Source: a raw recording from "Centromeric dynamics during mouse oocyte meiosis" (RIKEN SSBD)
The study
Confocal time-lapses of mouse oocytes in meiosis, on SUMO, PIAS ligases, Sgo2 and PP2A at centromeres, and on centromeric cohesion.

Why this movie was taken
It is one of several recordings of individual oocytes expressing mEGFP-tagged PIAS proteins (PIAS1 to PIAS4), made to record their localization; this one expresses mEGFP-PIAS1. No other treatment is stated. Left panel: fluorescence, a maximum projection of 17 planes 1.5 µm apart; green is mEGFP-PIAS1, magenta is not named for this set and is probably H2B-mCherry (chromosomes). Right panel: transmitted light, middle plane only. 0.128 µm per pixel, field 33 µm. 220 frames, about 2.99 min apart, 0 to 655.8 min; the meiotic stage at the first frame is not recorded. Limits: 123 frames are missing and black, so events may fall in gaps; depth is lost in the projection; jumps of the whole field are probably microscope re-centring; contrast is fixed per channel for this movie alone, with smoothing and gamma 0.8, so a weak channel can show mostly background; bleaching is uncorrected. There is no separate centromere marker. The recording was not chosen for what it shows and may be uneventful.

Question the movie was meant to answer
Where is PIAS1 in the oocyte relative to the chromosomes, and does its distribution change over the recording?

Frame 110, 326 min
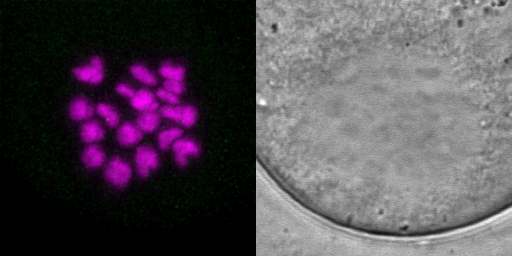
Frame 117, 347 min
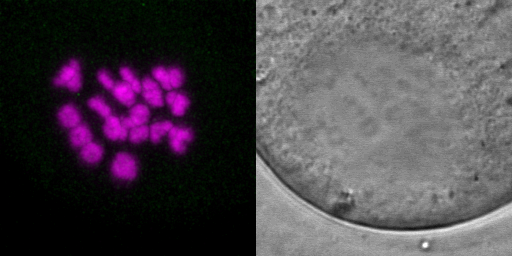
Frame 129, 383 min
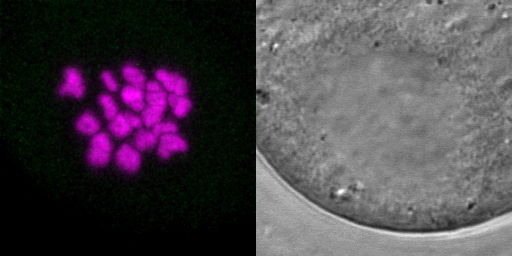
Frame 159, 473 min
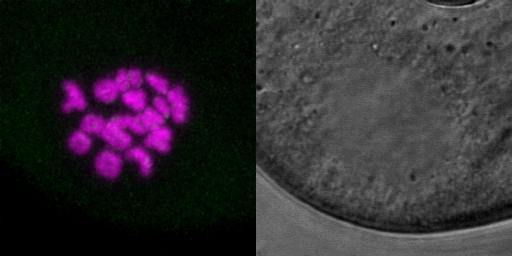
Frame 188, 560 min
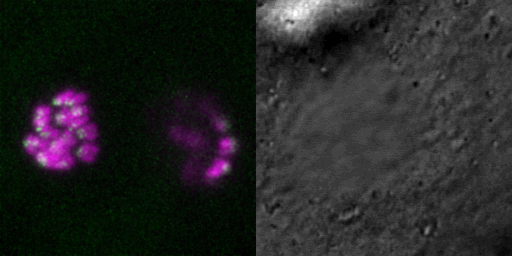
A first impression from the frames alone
PIAS1 returns to chromosomes as paired foci more than an hour and a half before anaphase I. The bivalents carry no detectable PIAS1 enrichment from 54 to about 419 min. Foci then emerge at 431-449 min, number about 40 by 473 min (close to two per bivalent) and brighten up to the split at 536-542 min. The bivalents are condensed throughout, so condensation does not trigger the return. CDK1 activity is known to be high across this period, so its rise at meiotic entry is also unlikely to be the trigger. Inference: a slow late-meiosis I change, such as build-up of a receptor, SUMO, Sgo2 or tension-dependent marks, creates the site. Accumulating mEGFP-PIAS1 crossing the detection limit is the main alternative, because the cytoplasm also rises modestly.

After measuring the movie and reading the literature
PIAS1 dots can precede chromosome separation in eggs
In two of four mouse eggs, a tagged SUMO-attaching enzyme, PIAS1, built up as dots at centromere-like positions more than an hour and a half before the chromosomes separated or without any separation being seen; in the other two the dots came only shortly before or during separation.

Untested first: no centromere marker, no endogenous PIAS1 and no perturbation are available, so site identity is inferred and the cause is unknown. The source paper could not be read.

After nuclear envelope breakdown, tagged PIAS1 leaves the chromosomes. In the oocyte given, L2, only a weak residue remains at 60-115 min and none at 200-350. Foci are suggested at 431 min, secure by 437 on three criteria, number about 35-43 at 473 and brighten until homologues separate at 536-542. The observation is confirmed. Steady H2B and chromosome area, and ring spots staying near zero, exclude focus, display and maximum projection as its origin; projection does prevent resolving two foci on every bivalent.

Simple accumulation past a detection limit fails. In L2 foci double every 22 min and cytoplasm every 205, and their ratio climbs from zero to 7.8. In L9 the ratio is -0.04 at 350-430 min and then rises on a plate still undivided at 656 min, in two rows of about 20 foci at its pole-facing edges. That number suits 20 bivalents with a centromere region at each side.

The long lead is not general. It exceeds 90 min, or no split is seen, in 2 of 4 PIAS1 oocytes (L2, L9). L6 shows foci at most 12 min ahead, and L13 none above threshold before the split, although weaker signal there cannot be excluded. One PIAS2 oocyte leads by 9-63 min depending on criterion. PIAS4 is not the clean negative I first took it for: its chromosome signal is strong early and rises again late, though spread along chromosomes.

One oocyte, L9, also carried bright foci at 89-101 min that faded by 131 while cytoplasm did not fall. This argues against a site first created in late meiosis I, but the other three PIAS1 oocytes lack comparable foci, and L9 had a bright patch between chromosomes at 179-248 min. An on-off-on cycle therefore rests on 1 of 4.

A late gain in binding is the best reading; whether it is a new receptor, a change in PIAS1, or self-reinforcing accumulation of the injected protein is open. PIAS at oocyte centromeres is already known, as stated in PMC8094117 citing Ding et al. 2018, almost certainly the source of this Fig1B file. What may be new is only the variable timing, ahead of anaphase in 2 of 4. Endogenous PIAS1 with a centromere marker at timed stages would decide.

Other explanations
1. Detection limit, foci a constant fraction of cytoplasm: excluded in L2 and L9. Under 5%.
2. Nonlinear or self-reinforcing accumulation of injected mEGFP-PIAS1, or a threshold of expression: for, exponential doubling of 22 (L2) and 27 min (L9) with cytoplasm still rising; against, L9 foci at 98 min with cytoplasm 4.7 and none at 350-430 with 9.0, though the early foci may be slow release of a large nuclear pool. About 30%. Per-movie contrast blocks comparison of absolute expression. Not separable from a receptor change with these data.
3. Anaphase-linked recruitment only: fits L13 and nearly L6; excluded as sole cause by L2 and L9. A boost at anaphase is compatible (L13 ratio 0.13 at 532 to 1.12 at 544; L6 1.18 at 473 to 5.4 at 514). Under 5% as sole cause.
4. Projection, focus, display or bleed-through: under 2%. Maximum projection raises noise peaks, but equally in the ring, where spots stay 0-3; red and chromosome area are steady at onset in L2. Projection does limit spot counts and pairing, and plate compaction can inflate values after anaphase.
5. Overexpression artefact: untested.

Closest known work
Nearest opened: PMC8094117, which states that PIAS ligases are known at centromeres in vertebrate mitotic cells and oocytes, citing Azuma 2005, Ban 2011, Ding 2018. Same place; differs in giving no oocyte time course. Left as possibly new: only the timing, before anaphase in 2 of 4 oocytes and variable between oocytes.
PMC12436617 (opened): cites Ding 2018 for SUMO/PIAS in pericentromeric cohesin maintenance after anaphase I; no PIAS imaging in the passages read.
PMC8206635 (opened): review citing Feitosa 2018 for SUMO2/3 at the centromeric region in MI and MII mouse oocytes; SUMO, not PIAS1.
PMC11496499 (opened): SUMO-2/3 co-localises with Aurora B in pre-MI, MI, MII mouse oocytes; no PIAS match.
PMC9194678 (opened): SUMO at pericentromeric heterochromatin in mouse oocytes; no matching PIAS1 time course in passages read.
PMC8013787 (opened) no SUMO/PIAS match; PMC8629431 (opened) nothing relevant in the passages returned.
PMC5222697, PMC6679583, PMC6138424 (abstracts only): SUMO/PIAS in the C. elegans bivalent ring; other site and organism.
Ding et al. 2018: no PMC text found, not opened.

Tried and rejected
A check gave no output; replaced by a check, which lacks L2 frames after ~512 min because the plate is too small for its null. Added for this revision: early-foci test in all movies. It went against generality: ratio at 60-115 min is 6.4 in L9 but 0.54 in L2, 0.27±noise in L6 and -0.11 in L13. PIAS2 had no distinct early foci by eye.
Withdrawn: 'PIAS4 shows no late foci'. A check had no PIAS4 values after 466 min, and a check shows its chromosome signal rising from about 10 to 28 and spots from about 20 to 35-40 by 656 min; by eye it is along chromosomes, not two rows. PIAS4 also has strong early signal (ratio 11 at 60-115 min, ~48 spots, falling to 3). It is not a clean negative control.
Also against: L9 is not cleanly off at 200-350 min (3.5±2.7), probably owing to a bright patch between chromosomes; it is off at 350-430 (-0.33±1.19). PIAS2 never reaches zero (2.0±0.8 at 200-350), and its lead is 63 min by signal but 9 by spot count (split ~442). L9 onset is 485 by eye, 518 by signal, 557 by spots. L13 is noisy. Missing frames blur times (L6: none from 474 to 511 min).

